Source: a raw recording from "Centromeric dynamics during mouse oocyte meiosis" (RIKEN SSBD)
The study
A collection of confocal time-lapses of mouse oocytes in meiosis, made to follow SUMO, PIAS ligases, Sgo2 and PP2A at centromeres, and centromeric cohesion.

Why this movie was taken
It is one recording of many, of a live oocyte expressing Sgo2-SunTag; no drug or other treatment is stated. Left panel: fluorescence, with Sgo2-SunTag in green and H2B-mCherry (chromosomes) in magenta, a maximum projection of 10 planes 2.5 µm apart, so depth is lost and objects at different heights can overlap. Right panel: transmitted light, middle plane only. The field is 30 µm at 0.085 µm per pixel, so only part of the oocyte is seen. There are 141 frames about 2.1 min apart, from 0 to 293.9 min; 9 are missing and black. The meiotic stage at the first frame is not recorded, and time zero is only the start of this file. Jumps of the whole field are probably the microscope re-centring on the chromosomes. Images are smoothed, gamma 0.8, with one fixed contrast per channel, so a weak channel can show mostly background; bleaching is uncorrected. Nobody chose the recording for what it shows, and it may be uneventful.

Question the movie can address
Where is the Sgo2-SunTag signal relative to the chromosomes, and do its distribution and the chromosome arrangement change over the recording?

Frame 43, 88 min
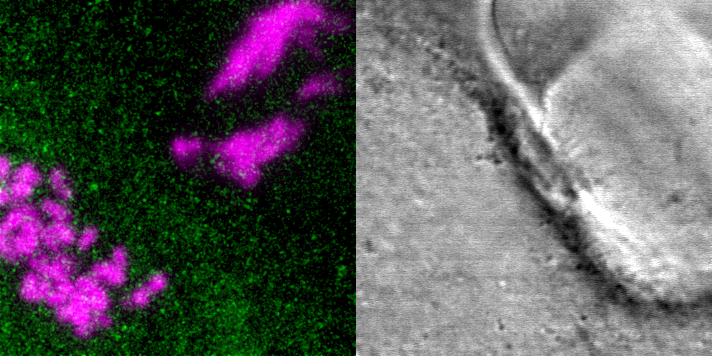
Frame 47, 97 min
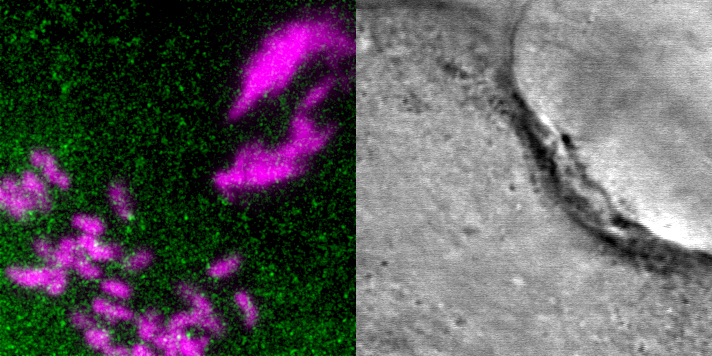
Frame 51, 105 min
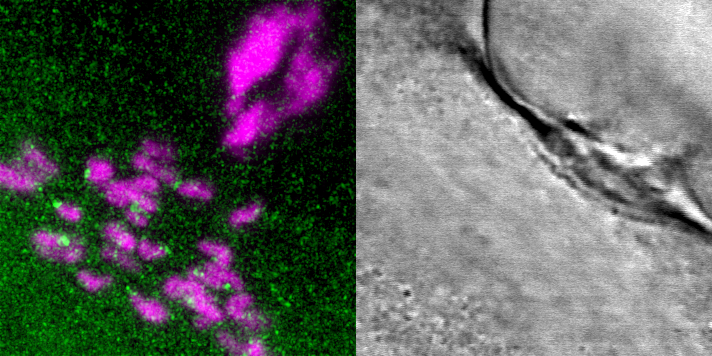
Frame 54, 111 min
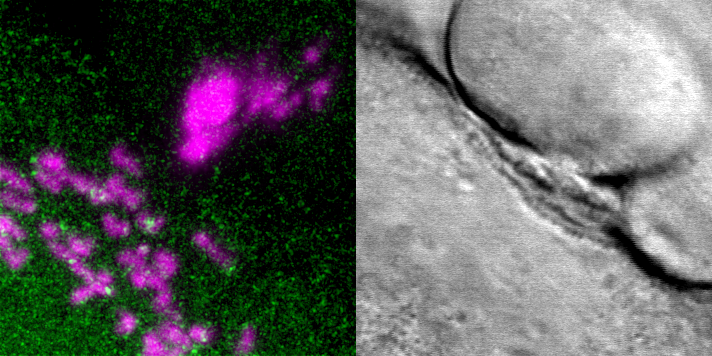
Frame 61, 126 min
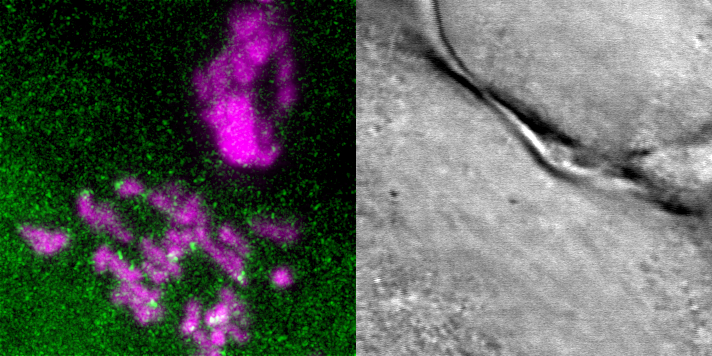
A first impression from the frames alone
The oocyte enters prometaphase II on schedule but cycles between order and scatter for over 200 min without a plate. Seen: the oocyte's chromosomes separate at 86-88 min, then alternately gather and disperse. The best order is a central stack at 235-267 min, which is lost again by 281-294 min. No two sets form. Known: other work reports 70 ± 20 min for congression in prometaphase II (PMC6680117). Inference: forces that orient and gather chromosomes are present, since rods repeatedly share an axis, but balance at the equator is not maintained. Unstable kinetochore attachments, an unstable or shifting spindle, excess tagged Sgo2/PP2A, partial sister loss, or culture and light stress could each cause this. Sibling recordings with unaligned endings favour a shared cause.

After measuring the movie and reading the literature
Egg chromosomes stay scattered and never line up
In all three filmed mouse eggs that entered the second meiotic division the chromosomes stayed scattered for two to three and a half hours without lining up, and the amount of DNA in the few pieces that could be measured suggests, but does not prove, that some sister chromatids had already come apart.

What limits this report comes first. The cause cannot be tested: there is no kinetochore or spindle label, no 3D stack, no reporter-only or unimaged oocyte. The claimed cycling between order and scatter failed its test: the best 5 µm slab holds about half of the chromatin throughout the last 80 min, and the supposed best order is no better than its sequel. And the evidence for separated sisters, though present, covers few bodies.

What is seen: an oocyte should gather 20 chromosomes, each a pair of sister chromatids, on a plate. Main passes anaphase I at 4-15 min and loosens its chromosomes at 86-95 min, on published schedule. No plate forms in the remaining 206 min. The same holds for L13 (about 190 min) and L19 (about 145 min), so 3 of 3 oocytes that reached this stage fail; L23 never leaves meiosis I. Early scatter is normal, up to 15 µm, but should resolve in 70 ± 20 min. In main 90% of chromatin still needs a radius of 9-13 µm near the end, beyond any face-on plate, and projection can only shorten distances. Main tightens slowly; L13 and L19 spread further.

What is inferred: some sisters have parted. As a share of all oocyte H2B, 79 of 126 compact body observations in main are half a dyad and 31% are a dyad. Tracked, these are 5 half-size and 2 dyad-size tracks, stable over time (CV 0.09), rarely with a half-size partner nearby (6 of 79). L13 and L19 agree, with noisier tracks. Before separation L13 has at most one such body per frame, and L19's metaphase I had 3 of 51. But they contain only 9-14% of the chromatin per frame, typically 4-6 of 40 chromatids; the rest is in unresolved clusters. Planes 2.5 µm apart could make 7-24% of intact dyads read half, enough to match main's number per frame, though not the excess of half over dyad size among measured bodies. Compact-body selection, some undersized anaphase bodies and L23's half-size readings also weaken it. I give partial sister loss 0.55 and slow congression of mostly intact dyads 0.35.

The nearest opened paper, PMC9858517, shows scatter after Rec8 removal. New here is only its occurrence without stated treatment in three Sgo2-SunTag oocytes. The likely source, Ding et al. 2018, concerns cohesion at this transition but was not available. Failure to align is real; a role for tagged Sgo2 is untested.

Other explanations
1. Mostly intact dyads in very slow or failed congression (unstable attachments or spindle), 0.35. For: separations up to 15 µm are normal in prometaphase II; dyad-sized bodies exist in all three oocytes; depth undersampling can make 7-24% of dyads look halved, 1-5 of 20, similar to the 4 per frame seen in main. Against: half-size outnumber dyad-size among measured bodies; 145-206 min scattered v 70 ± 20 min congression. Can coexist with partial sister loss.
2. Culture, light stress or oocyte quality as upstream cause. Untested; no unimaged control.
3. Excess tagged Sgo2/PP2A, as attachment disturber or dominant negative. Untested; all four oocytes express it, no reporter-only control.
4. Undeclared SUMO/PIAS manipulation. No treatment stated; untested.
5. Face-on stable plate: excluded by r90 9-13 µm in main.
6. Anaphase II or activation releasing the chromatids: unlikely; no two sets separate and no second polar body is seen.

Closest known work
NEAREST OPENED: PMC9858517. Rec8 Trim-Away in mouse eggs separates sisters and scatters chromatids through the spindle over 3 h, some realigning. Same: persistent scatter without anaphase. Differs: acute cohesin removal in metaphase II. Left as new: only that unaligned, scattered chromosomes occur without stated treatment, from prometaphase II entry, in 3 of 3 oocytes expressing Sgo2-SunTag.
PMC6680117 (opened): normal timing (40, 40, 70 ± 20 min) and up to 15 µm separation. Same early scatter; there, plates form.
PMC12436617 (opened): uninhibited separase gives single sisters at the MI-MII transition. Same stage; engineered cause, spreads.
PMC5612927 (opened): Mps1 inhibition gives partial single sisters after meiosis I. Same partial mix; drug cause.
PMC8629431 (opened): centromeric REC8 cleavage yields single chromatids after meiosis I, live. Engineered cause.
PMC8013787 (opened): no matching case in passages read.
Ding 2018: not available, not opened.

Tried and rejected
Face-on plate (excluded). Cycling (not supported). Absolute area as dyad/chromatid test (overlap). Watershed count as proof of more than 20 bodies (overcounts bivalents). First pooling without isolation, replaced by gaps, tracks and partner test. L23 as negative control: failed as such. It gives 48 half-size observations in 141 frames, at most 2 per frame, mostly at one slowly moving position at a time, 3 tracks at 1/38, 1/40, 1/45 with CV 0.06; a split bivalent (univalent, 1/40 in meiosis I) is the likely reason (inference), but an undersized reading is not excluded. Depth-sampling artefact: simulated, not excluded for individual bodies.

